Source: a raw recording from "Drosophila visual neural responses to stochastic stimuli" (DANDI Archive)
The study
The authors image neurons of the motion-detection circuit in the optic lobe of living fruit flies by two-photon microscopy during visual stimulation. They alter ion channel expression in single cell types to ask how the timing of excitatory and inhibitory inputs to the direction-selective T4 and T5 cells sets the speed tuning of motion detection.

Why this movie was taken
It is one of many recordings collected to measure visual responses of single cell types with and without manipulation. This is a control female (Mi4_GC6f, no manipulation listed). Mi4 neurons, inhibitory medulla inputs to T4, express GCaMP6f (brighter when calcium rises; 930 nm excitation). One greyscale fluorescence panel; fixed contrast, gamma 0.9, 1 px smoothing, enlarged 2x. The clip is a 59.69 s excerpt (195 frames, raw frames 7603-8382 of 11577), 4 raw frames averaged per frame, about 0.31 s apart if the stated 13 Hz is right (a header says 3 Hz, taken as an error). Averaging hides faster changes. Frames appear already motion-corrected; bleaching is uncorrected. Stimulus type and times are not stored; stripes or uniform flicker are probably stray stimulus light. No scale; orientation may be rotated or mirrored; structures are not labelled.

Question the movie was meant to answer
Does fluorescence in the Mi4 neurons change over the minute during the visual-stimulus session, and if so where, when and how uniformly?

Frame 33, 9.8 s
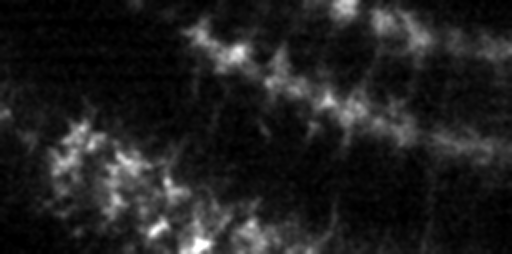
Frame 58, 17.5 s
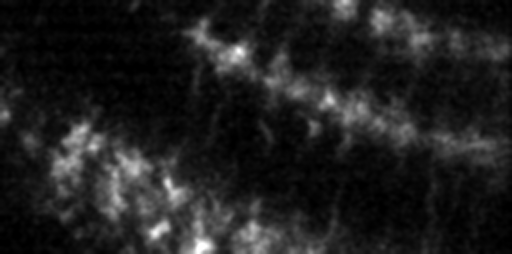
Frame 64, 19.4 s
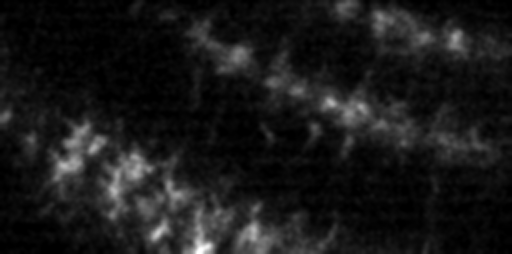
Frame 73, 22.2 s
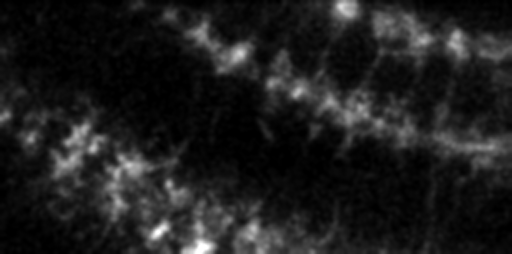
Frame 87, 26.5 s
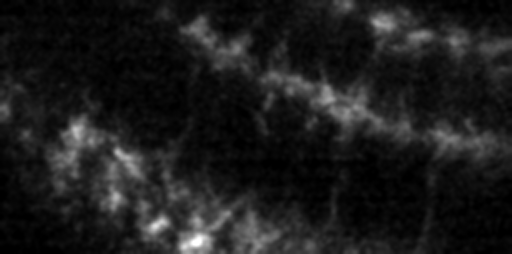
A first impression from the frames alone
One Mi4 column is phase-shifted against its neighbours: dim when the population rises, bright seconds later or during population troughs. Seen: the notes treat this column's solo events as separate, but across the movie they show a possible phase relation. At the population rises its varicosity is faint or modest while the neighbouring varicosity is bright (9.8-10.2, 31.7, 38.8-39.1, 57.8-59.7 s). It then brightens later (11.7 s; 32.3 s; 41.8-44.3 s; partly at 52.0 s). In troughs it is the brightest or among the brightest of its local neighbours (19.4-20.3 s, faintly at 30.5 and 49.2 s). The rise at 22.2 s is an exception, because there it is bright with the others. The delay varies from about 0.6 to 3 s. Inference: its receptive field may see the opposite contrast or a later part of the stimulus, or it may be suppressed when neighbours are active. Delayed or opponent drive in one column of a nominally uniform cell type would bear on how Mi4 inhibition is timed across T4 inputs. It is one column in one fly, so this could be stimulus geometry.

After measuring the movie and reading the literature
One Mi4 column keeps time; neighbours drift
One column of inhibitory fly visual neurons that looked late compared with its neighbours actually brightens at about the same point in six of six 10-second cycles, while the neighbours follow that rhythm less regularly, so the gap between them changes and looks like a delay.

The first reader proposed that one Mi4 column is phase-shifted, perhaps by delayed or opponent drive. The tests that interpretation needs came out against it: cross-correlation with the population peaks at zero lag, the late skew is no larger than chance (p=0.25), and correlation stays positive in each population state. The column trails in four of eight population rises, by 0.6 to 2.5 s, coincides in two and barely responds in two. Solo brightening near 20 and 48.5 s is real; at 30.5 s it is not clear.

The column itself is a real unit. Varicosity, neurite and middle-band tuft co-vary (varicosity-tuft r=0.93). With the population high, the varicosity changes 1.85-fold while neighbouring varicosities change by at most 10% and its shape is preserved. Depth was not measurable; flexible shape terms absorb a third of its independent variance, but varicosity-tuft coupling remains 0.89.

What sets the column apart is regularity. It brightens early in six of six 10 s cycles; two bright neighbours do so in two of six. Other cycles predict 34% of its variance (tuft 40%), with 10 s the best of 49 periods, and this survives correction for trying all of them (p=0.002). They predict none of the population mean. Only two of 32 regions in this movie pass the same criterion: this column and a site about 290 px away, which is weaker (corrected p=0.03). In other flies 27 of 227 regions pass, in four of five movies, and all 27 prefer 9.5 to 10.5 s.

I infer that the cycle is the visual stimulus, which this column follows more faithfully than its neighbours; their irregular shared signal makes the offset vary and look like a delay. That cause is untested. The irregular signal could be behavioural state, since walking raises activity widely in the fly brain, or a visual component reaching other receptive fields. The stimulus log, receptive-field maps and full recording are needed. Other weaknesses: six cycles, a period noticed before it was tested, two-thirds of the column's variance unexplained by the cycle, off-cycle events, and some 10 s power in the population too. Frame averaging and the excerpt cannot create a single-column difference, though the excerpt holds exactly six cycles and favours that spectral bin.

The nearest paper opened shows that Mi4 has local light-increment receptive fields (PMC8891015), which makes column differences expected; Tm9 is a documented variable columnar type. The source paper could not be opened. What remains is a modest single-fly case, not evidence for delayed inhibition.

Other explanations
(1) Retinotopic stimulus difference: V4 sees a different part of a patterned stimulus, so its cycle and the neighbours' extra signal are both visual. ~22%; cannot be separated without the stimulus log. Against a simple sweep: no obvious wave in the kymographs, and V5a just beyond V4 usually rises with the population.
(2) Local depth or motion artefact. ~6%. For: shape terms absorb 33% of V4's residual; z is not measured. Against: neighbours nearly flat, shape r=0.986, two separate arbors plus neurite co-vary, shifts uncorrelated.
(3) Column-intrinsic delay or kinetics. ~5%. For: 4 of 8 rises trail. Against: 2 of 8 coincide, zero-lag peak, lag p=0.25, 0.1 s delay at 0.1 Hz.
(4) Opponent polarity or suppression by active neighbours. ~3%. For: two solo trough events and dimness at 57.7-59.8 s. Against: positive correlation in each population state.
(5) Chance rhythm in six cycles. ~4%. Against: period-corrected p=0.002 and the same period elsewhere; for: V4 was singled out after viewing.

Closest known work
Nearest: PMC8891015 (passages opened). Mi4 membrane potential correlates positively with luminance, with averaged spatial receptive fields mapped by 2.8-degree noise. Same: Mi4, local receptive fields, so column differences are expected. Differs: averaged single-cell recordings. Left as new: only the simultaneous comparison of one cycle-following Mi4 column with less regular neighbours, in one fly.
PMC10882054 (passages opened): Tm9 varies in receptive-field size, timing and wiring; Mi4 is one of its constant inputs. Same: variation within a columnar type. Differs: Tm9.
PMC6823504 (passages opened): Mi1 imaged at ~13 Hz under ~10 min full-field stochastic flicker. Same: imaging rate. Differs: cell type and question; whether the present stimulus matches is unknown.
PMC10168698 (passages opened): walking raises activity widely, including GABAergic neurons. A possible source of the irregular shared signal; no Mi4 columns.
PMC8371135 (passages opened): OFF-pathway contrast opponency; Mi4 only as T4 input.
PMC13211874 (passages opened): C2/C3 feedback; nothing on Mi4 heterogeneity in the passages returned.

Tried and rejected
Fixed lag by cross-correlation (not significant). V4 residual against population derivative (-0.04). Opponency within population states. Travelling wave (none obvious). Shared stimulus sequence with rec_15982613 in overlapping raw frames (best r=0.24). Stray-light stripes: real (row correlation 0.51 vs null -0.02) but present throughout and unrelated to V4 or population (r=-0.15, -0.08), so they gave no stimulus times. Automated lag counts in other movies include motion edges and were not used. The neighbour V2 prefers 8 s (R2 0.16), not 10 s, after choosing among 49 periods. The lower-left spot (31,138) is uncorrelated with the population (0.02) but does not keep the cycle (-0.06).
Data handling: averaging four raw frames gives 0.31 s steps, so shorter delays are hidden, but cannot create delays of 1-2.5 s or separate one column from its neighbours. The 60 s excerpt holds exactly six 10 s cycles, which sharpens the spectral bin; the period scan does not depend on that bin, but a longer record could weaken the result. A single optical plane leaves out-of-plane neighbours and z-motion unmeasured. The 10 s figure depends on the stated 13 Hz rate.

